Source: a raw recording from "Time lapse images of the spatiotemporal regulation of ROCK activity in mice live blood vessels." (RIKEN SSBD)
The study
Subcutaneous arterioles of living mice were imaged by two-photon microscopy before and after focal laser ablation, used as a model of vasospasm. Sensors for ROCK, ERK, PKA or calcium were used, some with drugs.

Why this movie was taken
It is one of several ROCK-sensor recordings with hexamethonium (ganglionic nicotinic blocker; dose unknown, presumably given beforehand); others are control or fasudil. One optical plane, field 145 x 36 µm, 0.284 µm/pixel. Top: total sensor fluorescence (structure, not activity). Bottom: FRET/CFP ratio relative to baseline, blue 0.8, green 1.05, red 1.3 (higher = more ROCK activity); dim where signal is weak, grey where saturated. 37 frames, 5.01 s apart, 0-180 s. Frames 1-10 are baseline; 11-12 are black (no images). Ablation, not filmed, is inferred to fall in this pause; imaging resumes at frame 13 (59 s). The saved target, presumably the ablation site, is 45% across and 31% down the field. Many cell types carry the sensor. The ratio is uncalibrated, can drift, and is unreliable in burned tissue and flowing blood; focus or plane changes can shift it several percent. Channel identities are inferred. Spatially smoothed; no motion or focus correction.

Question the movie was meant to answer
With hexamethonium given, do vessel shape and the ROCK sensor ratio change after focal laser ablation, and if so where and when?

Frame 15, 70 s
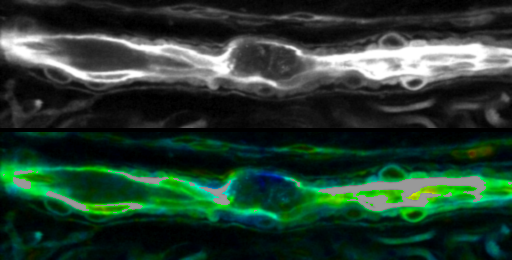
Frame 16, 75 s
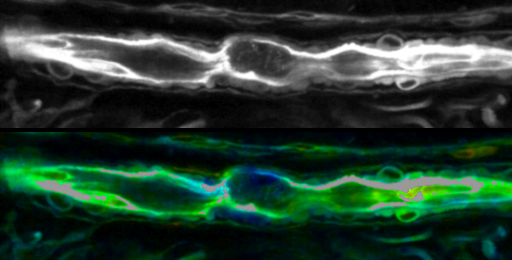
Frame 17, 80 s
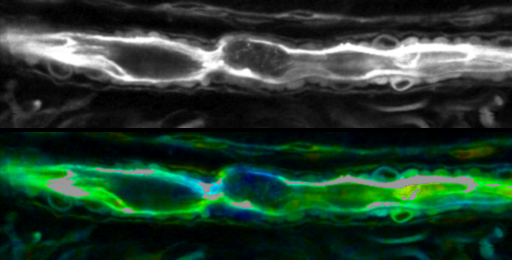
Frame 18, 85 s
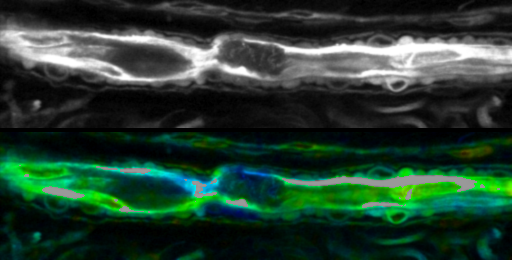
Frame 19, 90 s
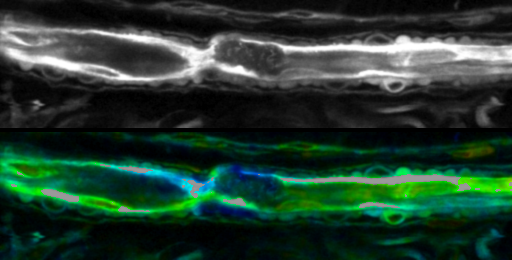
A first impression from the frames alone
The ratio fall follows cell geometry: around the vessel in muscle, along one wall in endothelium. Seen: the outer (muscle) layer turns low on both walls of the target pocket, including the wall opposite the target. The lining just inside that opposite wall stays near or above mid-scale. In the lining the fall is confined to the target-side wall and extends lengthwise, about 20 µm into the larger pocket and a shorter way on the distal side. Established: arteriolar muscle cells wrap around the vessel, and endothelial cells lie lengthwise. Inference: each injured muscle cell would appear low at both of its cut profiles, whereas the endothelial cells on the opposite wall are different cells and are spared. This would make the fall a cell-by-cell loss (damage, or ROCK inactivation passing along cells) rather than a halo of heat, light scatter or whole-field drift. Uncertain: the lining beside the pocket is partly saturated.

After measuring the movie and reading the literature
Far-side muscle goes low while lining is spared
After a laser burn on one side of a small artery, the ROCK sensor signal fell in a short stretch of muscle on the opposite side while the lining next to it stayed level; a similar contrast was clear in one of four other usable movies, and its cause is untested.

First, what is missing. No volume, viability dye or endothelial border marker exists, so that far-wall muscle belongs to cells cut at the target is inferred from anatomy, and the cause is untested. The far-side pattern is clear in the main movie and in one of four usable other movies.

Seen in the main movie: muscle opposite the target drops from 0.96 to 0.82 (at or below the display floor) over about 19 µm. The lining inside stays at 0.99-1.02, the outer layer at 0.94-1.00 and muscle farther along at 0.95-1.00, with ends 2-3 µm wide. On the target wall both layers fall, and the lining is low for about 30 µm one way and 15-20 µm the other, grading outwards. The far muscle falls during the 20-30 s after imaging resumes and does not dim with time. A small outer patch at the neck also reads low, 0.86-0.91 at frames 17-19, possibly overlap with muscle.

In fasudil 8b, muscle cells appear as separate round profiles. Four or five across from the burn read 0.89-0.93 at frame 20, while muscle on either side, the lining and outer cells read about 1.15-1.27, with a border under 2 µm. A smooth halo does not explain this. But it is mainly a failure to rise: that stretch was 0.91-0.96 at baseline, the surroundings rose, the plane shifted, and the stretch later drifts partly back.

The other three usable movies do not add a clear repeat. Control 4a has one low muscle spot that was already 0.92 at baseline. Hexamethonium 7f has low target-wall lining on both sides of the burn but no far muscle fall, and its opposite lining dips for a time. In hexamethonium 7c both linings fall. Control 191229 lost its plane.

The best reading is that, in main and 8b, wrapped muscle cells crossing the burn fail as whole cells. Direct far-side injury while the lumen was shut remains open. So does the meaning of 'failing': a damaged cell losing phosphorylation, or ROCK shutdown in a living one. A related reporter loses ratio late in necroptosis, and single mural cells can be ablated with the lumen undisturbed; that is the nearest paper opened, and only the far-wall ROCK-sensor pattern is left as new.

A single plane was imaged, so projection cannot have made the pattern, and smoothing would soften its borders. The source paper was not found. The practical point is modest: near a burn, score low ratio by cell layer as well as distance, and do not read it as ROCK regulation without a viability marker.

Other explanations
1. Heat, light or diffusible halo (about 10%). For: everything low lies near the target; target-wall lining grades outwards; both linings fall in 7c. Against: level or rising layers beside the low far muscle in main and 8b, with borders of 2-3 µm.

2. Muscle injured directly on the far side, being more sensitive or touching the burn while the lumen was shut (about 15%). For: also gives low muscle beside spared lining; the walls were close when imaging resumed. Against: adjacent muscle in 8b rises, with a step of about 0.25. Not excluded.

3. ROCK inactivation in living cells (about 20%, overlapping the cell-confined reading). For: slow fall over 20-30 s of imaging, brightness kept, partial drift back in 8b. Against: position at the burn and an abrupt stop at the next muscle cell. Not separable from damage here.

4. Focus, plane, drift or display artefact, or saturation (about 5% for main, 15% for 8b, where the plane shifted and most of the field rose). Against: adjacent layers in the same frames differ, over many frames; bright lining bleeding into muscle would raise, not lower, its ratio.

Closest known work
Nearest opened: PMC9205398 (passages read), two-photon ablation of single brain pericytes. Same: one vessel-wall cell can be killed and its territory lost while the lumen is undisturbed; an off-target neighbour should not die. Differs: capillary pericytes, loss of fluorescence, no ROCK sensor, no far-wall readout. Left as new: only the far-wall ROCK-sensor pattern in arteriole muscle beside spared lining, in 2 movies.

PMC9722793 (passages read): the SMART FRET/CFP ratio rises and then abruptly declines in necroptotic macrophages, which the authors suggest could be release of sensor through ruptured membrane. Same: a ratio fall can accompany death. Differs: sensor, cell type, and here brightness is kept.

PMC10942987 (unrelated passages only): arteriole smooth muscle after ischaemia; no match seen.

PMC11548655 (abstract only): RhoKAR, calcium-dependent ROCK activation, which would predict a rise.

PMC4188025 (abstract only): two-photon calcium sensor in mouse arterioles; no ablation mentioned.

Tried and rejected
- Whole-field drift in the main movie: rejected, far muscle and opposite lining stay near baseline. Not rejected in 8b, where most of the field rises by about 0.1-0.2.
- Dimming as evidence of sensor leak: not seen.
- Control 4a as a repeat: downgraded. No cluster below 0.86; the spot is 0.92 at frame 10 and 0.88-0.90 at frames 20-37, a change close to noise. Neighbours stay near 1.0.
- 7f far-wall muscle: no fall (0.94-1.08 at frame 26, 0.90-1.03 at frame 37). Its opposite lining is not uniform: it dips to 0.87-0.96 at x=300-350 in frames 22-26. Its target-wall lining is 1.12-1.19 at the target itself and low on either side.
- 7c: both linings fall to 0.90-0.95 left of and around the target by frame 37; its small low patch (x 245-257, 0.83) is on the target side.
- Projection, averaging or excerpting: one optical plane, so no projection. Spatial smoothing would blur, not create, the borders. Band medians could mix thin layers (outer band at the neck; 8b late frames). Ratios come from clipped colours, so depth below 0.80 is unknown. The unfilmed pause hides the moment of injury and the first response.
- Not run: single-cell tracked traces in 8b and 4a over all baseline frames; the 8b baseline rests on frame 10. The tool budget was spent.

